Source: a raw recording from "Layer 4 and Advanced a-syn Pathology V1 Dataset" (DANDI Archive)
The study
The authors inject alpha-synuclein preformed fibrils, which seed Lewy-like aggregates, into mouse primary visual cortex (V1) and image neuronal calcium there in living mice, in layer 4 at 3-6 months and in Thy1-jRGECO1a mice at an advanced stage (11-13 months).

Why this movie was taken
It is one of many runs collected to follow V1 activity. Mouse 1161, Thy1-jRGECO1a, 13 months after injection; whether it received fibrils or was a control is not stated. The run is labelled DG, read as drifting gratings; stimulus times are not stored. Two-photon imaging of jRGECO1a, a red indicator in excitatory neurons that brightens when they fire and does not label aggregates. Left: fluorescence, fixed contrast. Right: rise above each pixel's 30th percentile in this clip, 0% (black) to +31% (white); fine speckle is noise and embossed edges are tissue motion. The clip is 59.6 s, 150 frames, 0.4 s apart, from raw frames 318-917 of 1500 (10 per second, 4 averaged per frame), rigidly aligned and smoothed in time and space, so brief or faint events may be blurred. Bleaching is not corrected. Scale not recorded; the picture may be rotated or mirrored.

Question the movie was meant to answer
What calcium activity, if any, do excitatory neurons in this field show during the visual stimulation run, where and when?

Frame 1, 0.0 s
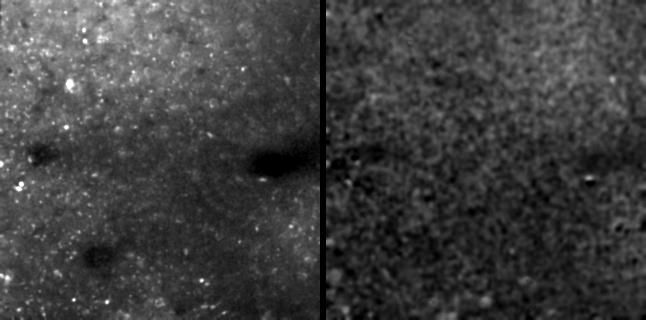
This is visual cortex in a living mouse, where excitatory neurons carry jRGECO1a, a sensor that brightens when spikes open voltage-gated channels and calcium enters. Their cell bodies sit in neuropil, a felt of dendrites and axons whose pooled calcium gives a diffuse glow. In healthy V1, a drifting grating drives neurons tuned to its orientation and direction, so activity should appear as transients in particular cells, perhaps with a shared neuropil rise. The run probes whether such responses occur in this 13-month animal; its fibril status is unknown, and the sensor cannot show aggregates.

At this moment the network looks mostly quiet. The neuropil is slightly above its low baseline across the upper field, probably weak pooled activity or not-yet-bleached signal, and a few faint, roughly soma-sized patches near the lower edge may be modestly active cells. The many steady bright puncta need not be firing: they could be neurites, or sensor stored in lysosomes (known for red indicators of this family) or age pigment. The dark gaps are probably blood vessels, which lack sensor and shadow tissue below. The paired bright and dark edge beside the largest gap reflects tissue displacement, not a calcium event.

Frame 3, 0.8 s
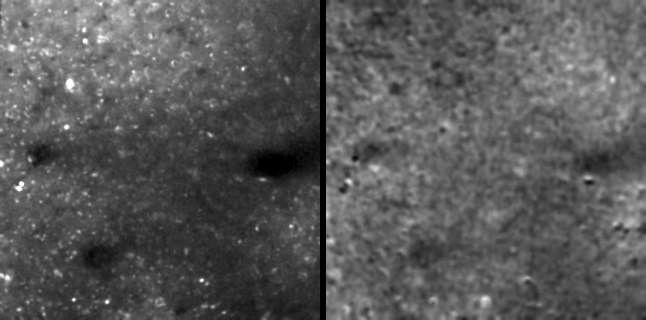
The excitatory network appears to enter a shared, diffuse rise in calcium: within 0.8 s, jRGECO1a signal climbs by several percent through neuropil across most of the field, step by step rather than in one jump. Many dendrites and axons probably became active together, through visual drive or a spontaneous or arousal-linked fluctuation; without stimulus times these cannot be separated. The vessel-like gaps lag behind the surrounding tissue, which favours a signal from sensor-bearing processes over a uniform brightness change, and bleaching could only lower it.

The rise is uneven, weaker in the upper left, where dark and bright edges around puncta have sharpened. The tissue has therefore also shifted slightly, and a small change in focal depth could contribute. The few soma-sized patches near the lower edge persist but stand out no more clearly, so I see no convincing recruitment of individual cells, only a probable population-level change.

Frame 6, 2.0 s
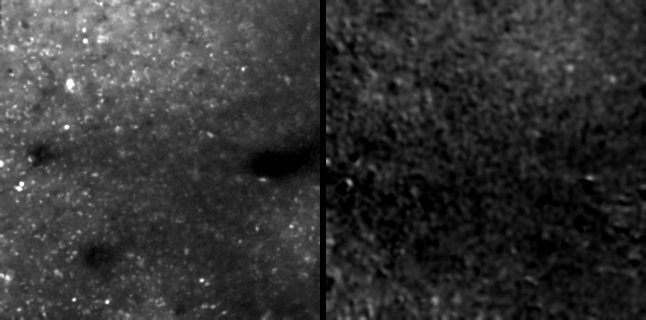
The shared calcium rise collapses: jRGECO1a signal across the neuropil begins falling by 1.2 s, drops most steeply by 1.6 s, and is close to its low baseline at 2.0 s. The pooled dendrites and axons have probably stopped firing together, leaving pumps and exchangers to clear calcium while the sensor releases it. A fall within about a second fits this sensor's known decay, and is too fast and too reversible for bleaching. The vessel-like gaps lose their contrast as the surrounding tissue dims, again pointing to sensor-bearing processes as the source.

The upper right neuropil stays slightly elevated, so the decline is uneven. The clearest soma-sized patch near the lower edge is still distinct at 1.2 s, then fades almost completely, which makes a brief response in one cell more plausible. However, edges around puncta and the largest gap change over the same interval, so tissue movement or a focal shift may contribute. Nothing ties this episode to a grating.

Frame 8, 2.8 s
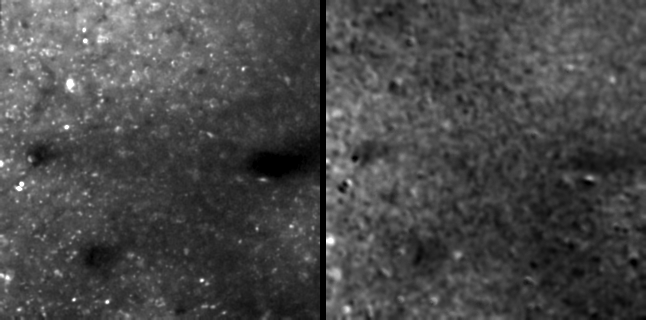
The neuropil begins a second shared calcium rise, only about a second after the first collapsed. jRGECO1a signal starts up by 2.4 s and climbs again by 2.8 s, most strongly through the left and lower left tissue, while the lower right lags and the already elevated upper right changes less. Local dendrites and axons, and perhaps incoming excitatory axons, are probably active together again. The vessel-like gaps again stay dark as the tissue around them brightens, as expected if labelled processes carry the signal.

This rise has a different spatial weighting from the first, so the two episodes may engage overlapping but unequal populations. Visual drive and spontaneous or arousal-linked fluctuation both remain possible, and two episodes do not establish a rhythm.

A compact spot beside the lower left gap brightens slightly beyond its surroundings, possibly a small active soma or process. A patch at the left margin also brightens, but shifting edges around nearby puncta make motion a serious alternative there.

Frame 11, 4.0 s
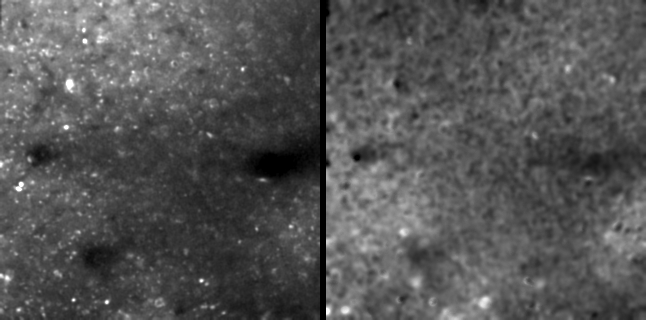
The second shared rise spreads and then levels off: jRGECO1a signal climbs across most of the neuropil by 3.2 s, including the lagging lower right, stays high at 3.6 s, and eases only slightly in the upper and central tissue by 4.0 s. The lower tissue holds nearly all its gain, so the pool is still active rather than past its episode. Activity now looks more local. By 3.6 s several compact, roughly soma-sized spots along the lower edge, and one just above the lower left gap, stand out from their surroundings. Most persist at 4.0 s as the upper neuropil dims, so a few neurons have probably fired beyond the pooled drive. The edges beside the largest gap weaken meanwhile, making motion a poorer explanation for these spots.

A broad patch at the lower right margin also stays elevated, perhaps a locally active group of processes, although a shift of the nearby vessel's shadow could contribute. The left-margin patch and the spot beside the lower left gap fade, so neither is yet a secure cell response. Stimulus drive remains untestable here.

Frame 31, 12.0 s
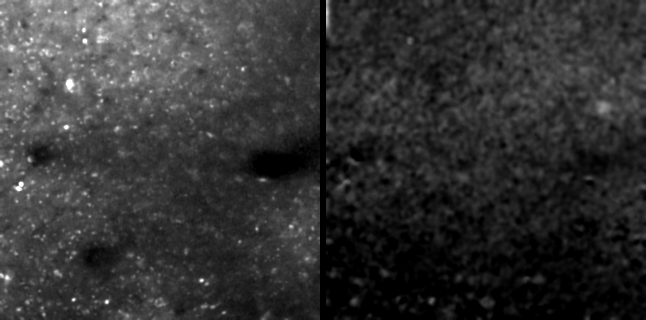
The excitatory network now makes its two strongest shared rises so far, and single neurons stand out clearly within them. From its 4.0 s plateau, jRGECO1a signal in the neuropil climbs to a peak at 4.8 s, strongest through the middle and lower tissue, and subsides by about 6.8 s. A second surge starts abruptly at 8.4 s and peaks at 8.8 s, just as strong on average but weighted to the upper right, then collapses to a field-wide low by 10.4 s. A weaker rise peaks at 11.6 s and is already fading at 12.0 s, first in the lower tissue. The peaks at 0.8, 4.8 and 8.8 s are 4.0 s apart, although the 11.6 s rise falls off that beat. Such spacing would suit a repeating visual drive, but a slow internal rhythm could also produce it.

The clearest neuron lies just below the mid-left gap. It appears at 4.4 s, reaches about 50% above its low level near 5.2 s, is still bright at 6.0 s as the pool fades, and fires again more weakly at 9.2-9.6 s. A round shape, a return in one place and strong contrast favour spiking over displacement. A cell below the lower-left gap and others along the lower edge brighten with the 4.8 s rise. A soma-sized spot above the largest gap exceeds its surroundings near 5.2, 8.8 and 12.0 s, so it is probably recruited with the population.

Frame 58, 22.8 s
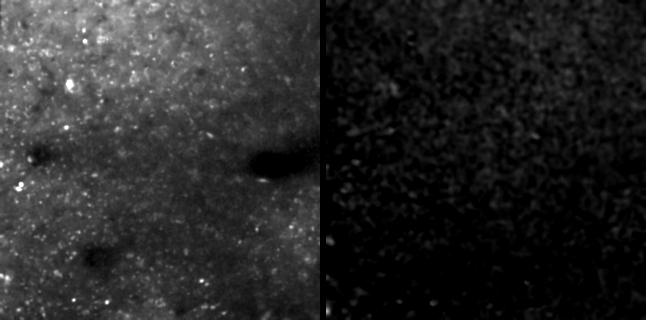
The excitatory network goes through five shared calcium rises in this stretch, most of them weaker than the two large ones before. The neuropil jRGECO1a signal peaks near 12.8-13.2, 15.2, 16.8, 19.6 and 21.2 s, with the 16.8 s rise the strongest, then falls to a low at 22.8 s, deepest in the lower tissue. The rises near 13, 16.8 and 21 s continue the 4 s beat of 0.8, 4.8 and 8.8 s; those at 15.2 and 19.6 s fall between. A regular drive with extra, less regular episodes therefore describes the pool better than a single fixed interval. The 16.8 s rise favours the upper right, like that at 8.8 s, whereas those at 15.2, 19.6 and 21.2 s favour the lower left, so different pools of processes probably dominate different episodes.

The neuron below the mid-left gap responds only weakly now, near 12.8 and 19.6 s, so its early strong firing has waned. A soma-sized spot at the lower edge stands out at 18.8 s and sharpens at 19.2 s, before motion edges intensify, making it a plausible active neuron. The candidate above the largest gap shows no clear response here. A much brighter spot at the left margin appears by 20.4 s, peaks at 20.8-21.2 s and fades; strong displacement then makes a punctum sliding into view as likely as firing.

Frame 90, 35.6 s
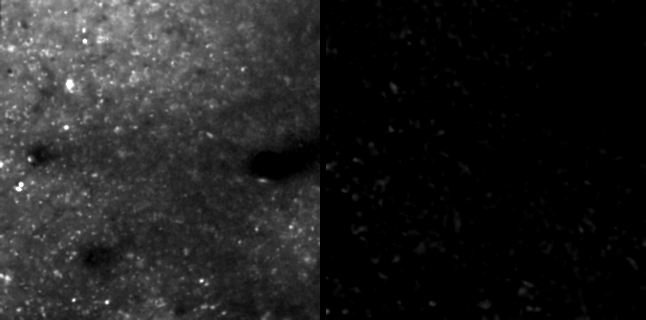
The excitatory network still cycles between shared activity and quiet, and individual neurons again fire on their own schedule. Neuropil jRGECO1a signal surges at 24.8 s, most strongly in the upper right, then is nearly gone by 26 s. The next rise builds slowly from the left and lower tissue at 27.6-28.0 s, reaches the upper right by 28.8 s and fades after 29.2 s. A third begins in the lower tissue at 31.6 s, spreads by 32.8 s and collapses by 33.6 s. These peaks, near 24.8, 29 and 32.8 s, keep the 4 s beat; a further rise at 34.4 s, favouring the left and lower left, falls off it.

A neuron between the two left-hand gaps stands out at 28.8-29.2 s. As the third rise collapses, about four soma-sized spots near the lower edge stand out sharply. One is already present at 32.0 s and dims by 34.0 s, while a neighbour appears only at 33.6 s and stays bright. This staggered timing, with weak motion edges, favours separate spiking cells.

Two brief compact spots flank the mid-left gap at 34.4 s. They are probable cells, though displacement of a bright punctum clouds the outer one. By 35.6 s calcium is near baseline field-wide; bleaching may deepen this low but cannot explain such fast reversals.

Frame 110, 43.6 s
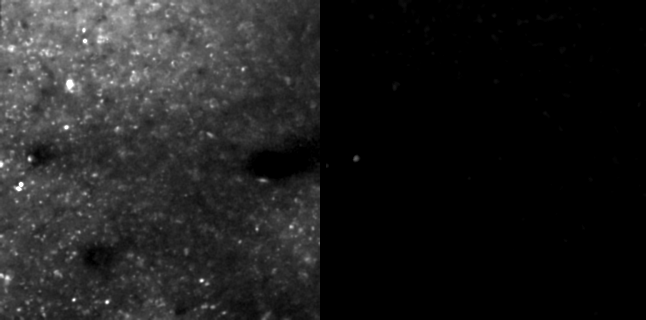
The network passes through three more shared calcium rises and then its most complete quiet so far. The neuropil jRGECO1a signal peaks across most of the field at 36.8 s, more weakly and mainly in the lower left at 39.2 s, and again field-wide at 40.4-40.8 s, with the mid-left vessel-like gap staying dark. The rises at 36.8 and 40.8 s stay on the 4 s beat; the one at 39.2 s does not. Signal then drains from the right first, while processes on the left stay elevated to about 42.0 s, so activity probably ends at different times in different local pools.

Three compact spots follow one another after the shared peak. The elongated one between the left-hand gaps, where a neuron stood out near 29 s, is up from 40.4 s and lasts to 42.4 s. The one just above the lower-left gap, a site active near 3.6 s, peaks only at 42.0 s. A third, on that gap's mid-field side, appears at 42.8 s as the pool quiets. They are probable neurons, although strong motion edges until 42.4 s leave doubt about the first two.

By 43.6 s almost nothing exceeds baseline except a punctum beside the mid-left gap. It has been bright in the plain fluorescence since the start, so its rise here need not be firing. The field's lowest brightness has fallen by about a tenth since the start, so bleaching, a focal shift or greater blood absorption may deepen this low.

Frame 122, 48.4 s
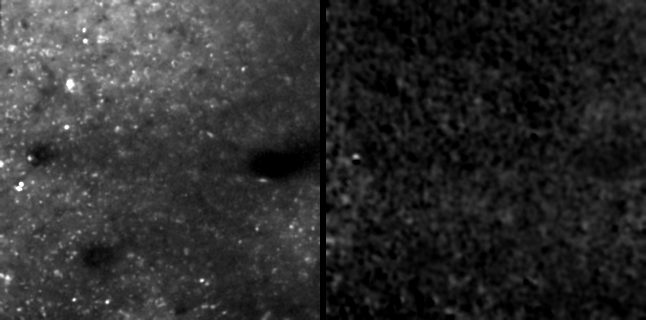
The excitatory network leaves its deep quiet for a clear shared calcium rise, makes a weaker regional one, and then starts another. Neuropil jRGECO1a signal appears first on the right and centre at 44.4 s, with the left lagging, peaks across most of the field at 44.8 s with most weight in mid-field, and is gone by 46.0 s. Raw fluorescence gains about 10% from trough to peak, as much as many earlier rises, so the faint look against baseline partly reflects bleaching beneath it. This right-first order differs from the previous left-weighted episode, so the leading pool of processes probably varies. The 44.8 s peak follows that at 40.8 s by 4.0 s, keeping the beat. A brief, smaller rise at 47.2 s, mostly in the left and middle tissue, falls between beats, and by 48.4 s a new rise spans most of the field, weakest at the top.

No neuron clearly fires on its own. The punctum beside the mid-left gap stays bright through both quiet and active phases, and by 48.4 s has a dark edge beneath it, which supports displacement. The specks above it at 46.8-47.6 s mostly coincide with steady bright puncta, so they are probably motion too.

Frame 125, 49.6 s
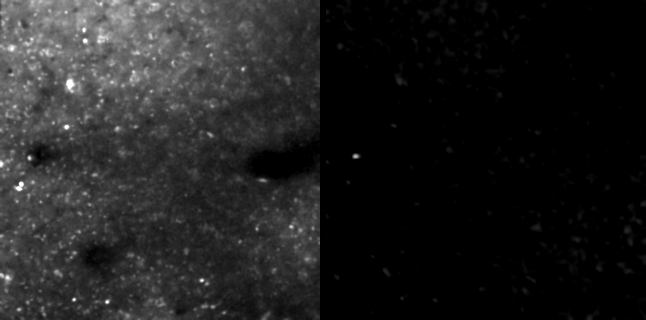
The excitatory network turns the faint rise into a brief, near-field-wide calcium surge, then falls quiet again. Neuropil jRGECO1a signal jumps at 48.8 s, strongest in a band below mid-field and along the left margin and weakest at the top, has fallen sharply by 49.2 s and is near baseline at 49.6 s. Dendrites and axons probably fired together briefly before calcium was cleared. Raw fluorescence climbs about 15% from the preceding trough, nearly as much as at 8.8 s, so bleaching has not abolished the response.

Two compact spots rise above this pool: one at the lower edge beyond the lower-left gap, and one below the bright left-margin puncta. Both remain faintly visible at 49.2 s and are lost by 49.6 s, so they may be cells recruited with the population. The punctum beside the mid-left gap outlasts the surge, again unlike a transient. The largest gap looks broader at 49.6 s, so a focal shift may deepen this low. The surge comes 4.0 s after the 44.8 s peak, on the beat kept since the start. A repeating visual stimulus would explain that timing, though none is recorded.

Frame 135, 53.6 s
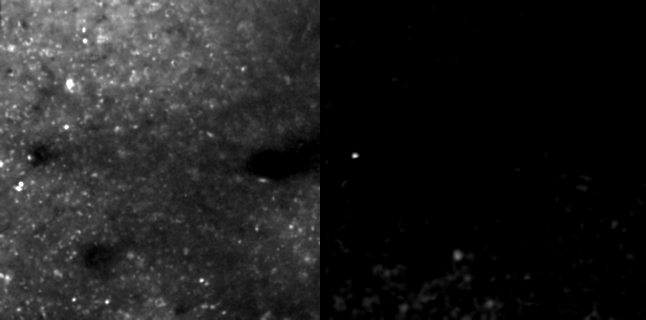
The excitatory network produces two more shared calcium rises separated by near-total quiet, and one neuron's activity now stands out more clearly from the pool. Neuropil jRGECO1a signal rises weakly by 50.8 s through a mid-field band, strongest on the left, and is gone by 51.6 s. It returns more strongly across the lower two-thirds by 52.4 s, fades from the left first by 52.8 s, and survives at 53.6 s mainly as patches along the lower edge. The top barely joins either rise, perhaps from weaker recruitment or bleaching below its baseline.

A soma-sized spot beside the lower-left gap, toward mid-field, is faint at 50.4 s, clear at 50.8 s and absent at 51.6 s. It reappears faintly at 52.8 s and is distinct at 53.6 s, after most neuropil has quieted. Its return in one place with little edge artefact favours a spiking neuron. The mid-left punctum stays bright even at 51.6 s, again suggesting displacement.

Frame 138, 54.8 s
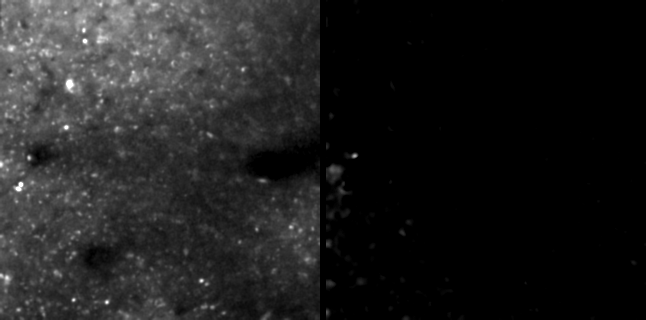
The excitatory network finishes its latest shared episode and goes quiet almost everywhere, while a small pool of processes at the left margin begins to rise. The lower-edge neuropil patches thin out from 54.0 s and are nearly gone by 54.8 s. The soma-sized spot beside the lower-left gap dims by 54.0 s and is lost by 54.4-54.8 s. This stepwise fade fits calcium clearance and sensor decay after a burst of spikes, and supports reading the spot as a neuron that briefly outlasted the pool.

At the left margin, the jRGECO1a signal appears at 54.4 s and spreads downward by 54.8 s, with its brightest patch beside the bright puncta. Local processes may be starting another left-weighted episode, but a streak at those puncta from 54.0 s and the nearby image border make displacement a serious alternative. A faint spot just above the lower-left gap, near the site flagged at 4 and 42 s, is only a possible cell. The mid-left punctum still persists through quiet, unlike a transient.

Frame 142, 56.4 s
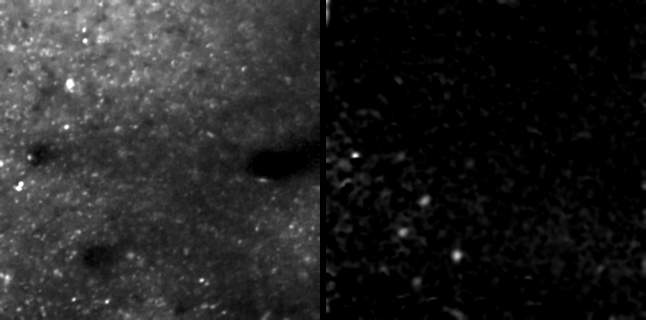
Several neurons near the lower-left gap now become active in a staggered sequence, the clearest cell-by-cell activity since 33-34 s. The cell on the gap's mid-field side returns by 55.6 s, its third appearance since 50.8 s, and is still bright at 56.4 s. The faint candidate just above the gap strengthens into a compact spot, upgrading it to a probable neuron. A third spot, farther above, is faint at 55.6 s and distinct at 56.4 s; a weaker one below the gap is only possible. The first three stand out at 56.0 s, when the neuropil is nearly quiet, and lack paired dark edges, so spiking in these cells is likelier than displacement.

The left-margin jRGECO1a rise spreads inward, peaks at 55.6 s and recedes by 56.0 s, making local pooled activity more plausible, although smearing and crescents at puncta show concurrent motion. By 56.4 s a faint rise reappears, mostly in the lower tissue. The mid-left punctum keeps its dark lower edge, again suggesting displacement.

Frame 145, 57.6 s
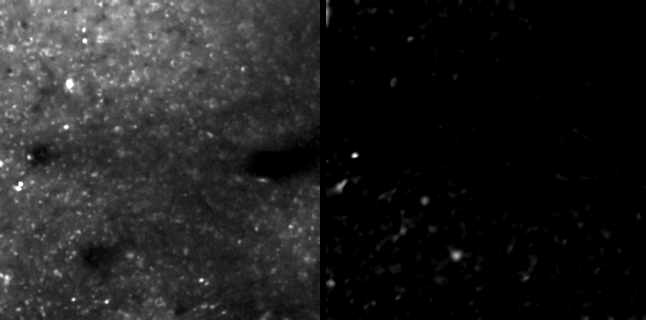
The excitatory network fires another brief shared episode and falls quiet, while three neurons around the lower-left gap follow their own time courses. Neuropil jRGECO1a signal jumps by 56.8 s across most of the field, weakest at the top, with the largest vessel-like gap staying dark. It retreats to the lower tissue by 57.2 s and is nearly gone at 57.6 s.

The cell on the gap's mid-field side stays bright through 57.2 s and only dims at 57.6 s. Roughly 2 s of elevated calcium probably means repeated spiking rather than one brief event. The cell farther above fades steadily after 56.8 s. The one just above the gap drops faster and is almost lost, leaving faint strands that could be its dendrites or just noise. These unequal decays across the pool's rise and fall argue against neuropil contamination. The weak spot below the gap fades and remains unproven.

At the left-margin puncta, a bright streak beside a dark hole again indicates displacement.

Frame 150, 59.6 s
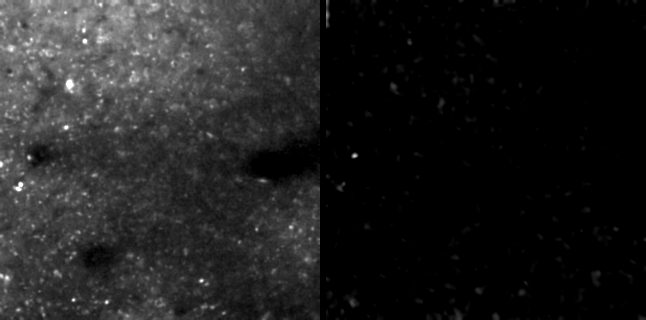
The excitatory network drops into near-complete quiet, then makes one last weak shared calcium rise. The three cells around the lower-left gap are all lost by 58.0 s, as the remaining neuropil jRGECO1a signal vanishes too. The mid-field-side cell had still been distinct 0.4 s earlier, so its firing probably stopped, but such an abrupt field-wide loss may include a slight focal shift or a darker background.

Calcium stays low through 58.4 s. A faint rise then begins in the upper-left and right tissue at 58.8 s, spreads by 59.2 s with most weight on the left, and is almost gone by 59.6 s. No cell stands out. The upper tissue joins this time, so bleaching alone cannot explain its weak part in the preceding episodes.

The mid-left punctum stays bright throughout, unlike a transient. Overall, the pool kept a 4 s beat, with a shared rise within 0.4 s of every beat from 0.8 to 56.8 s, plus extra rises such as this one between beats and a few separately timed neurons. The beat probably reflects the gratings, but without stimulus times that stays an inference.

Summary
Excitatory neurons admit calcium when they spike, and jRGECO1a reports it both in single cell bodies and as a pooled glow from dendrites and axons. In this field the pool rose and fell throughout, on a beat of 4.0 s: a shared rise came within 0.4 s of every beat from 0.8 to 56.8 s. The strongest peaked at 4.8, 8.8 and 48.8 s. Weaker rises fell between beats, as at 11.6, 15.2, 19.6, 34.4, 39.2, 47.2, 50.8 and 59.2 s. Most faded within 1-2 s, as expected when spiking stops and calcium is cleared. Their leading regions varied.

A few neurons stood out from the pool: one below the mid-left gap at 4.4-6.0 and 9.2-9.6 s, the brightest of all, then waning; lower-edge cells at 32-34 s; and cells around the lower-left gap at 42-43 and 50-57 s. Baseline brightness fell by about a tenth, so the deeper late quiet, as at 43.6 s, partly reflects bleaching, focal drift or blood absorption.

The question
The movie answers this partly. Activity takes two forms: shared neuropil rises paced at 4 s across most of the field, weakest at the upper left, and sparse, separately timed signals from probable neurons, most of them in the lower and left tissue.

The pacing makes stimulus drive likely. Three other runs labelled as gratings, one from this mouse, show the same 4 s beat (a fourth only weakly), whereas a spontaneous run from this mouse does not. In other work, V1 neuropil responds to gratings strongly and more reliably than cell bodies (PMC5519560). Stray light from a screen is unlikely, because the smaller dark gaps brighten less than half as much as nearby tissue, and residual image shift barely follows the beat.

It does not prove the link, because stimulus times are missing. Nor does it reveal tuning, a disease effect or firing rates: fibril status is unknown, motion mimics some responses, and brief events are blurred.

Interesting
1. The pool keeps a 4 s beat while the leading region changes: upper right at 8.8 and 24.8 s, left and lower tissue at 27.6-28.0 s, right and centre at 44.4 s. Grating drive probably sets the beat, and different local pools or incoming axons may lead each time. Confidence is high in the beat, moderate in its cause and in the regional changes. Test with stimulus times, pupil and running records, and a calcium-insensitive reference fluorophore.

2. Neurons followed the pool unequally. The cell below the mid-left gap lagged the 4.8 and 8.8 s peaks by 0.4-0.8 s and then faded out, perhaps through adaptation. The one on the mid-field side of the lower-left gap appeared at 42.8, 50.8, 53.2-53.6 and 55.6-57.6 s, sometimes as the pool quieted, perhaps from a distinct input. I am fairly confident that both are cells, but not of the causes. Test with neuropil-subtracted traces from the unaveraged frames, over repeated gratings.

3. A punctum beside the mid-left gap is bright in the plain fluorescence from the start, but crept about two pixels between about 42 and 53 s while a nearby punctum stayed put, so it seemed to light up above baseline. Local tissue or vessel-wall movement is likeliest; a moving perivascular cell is a guess. Confidence in the displacement is high, in its cause low. Test with z-stacks over time, autofluorescence spectra and vessel labelling.

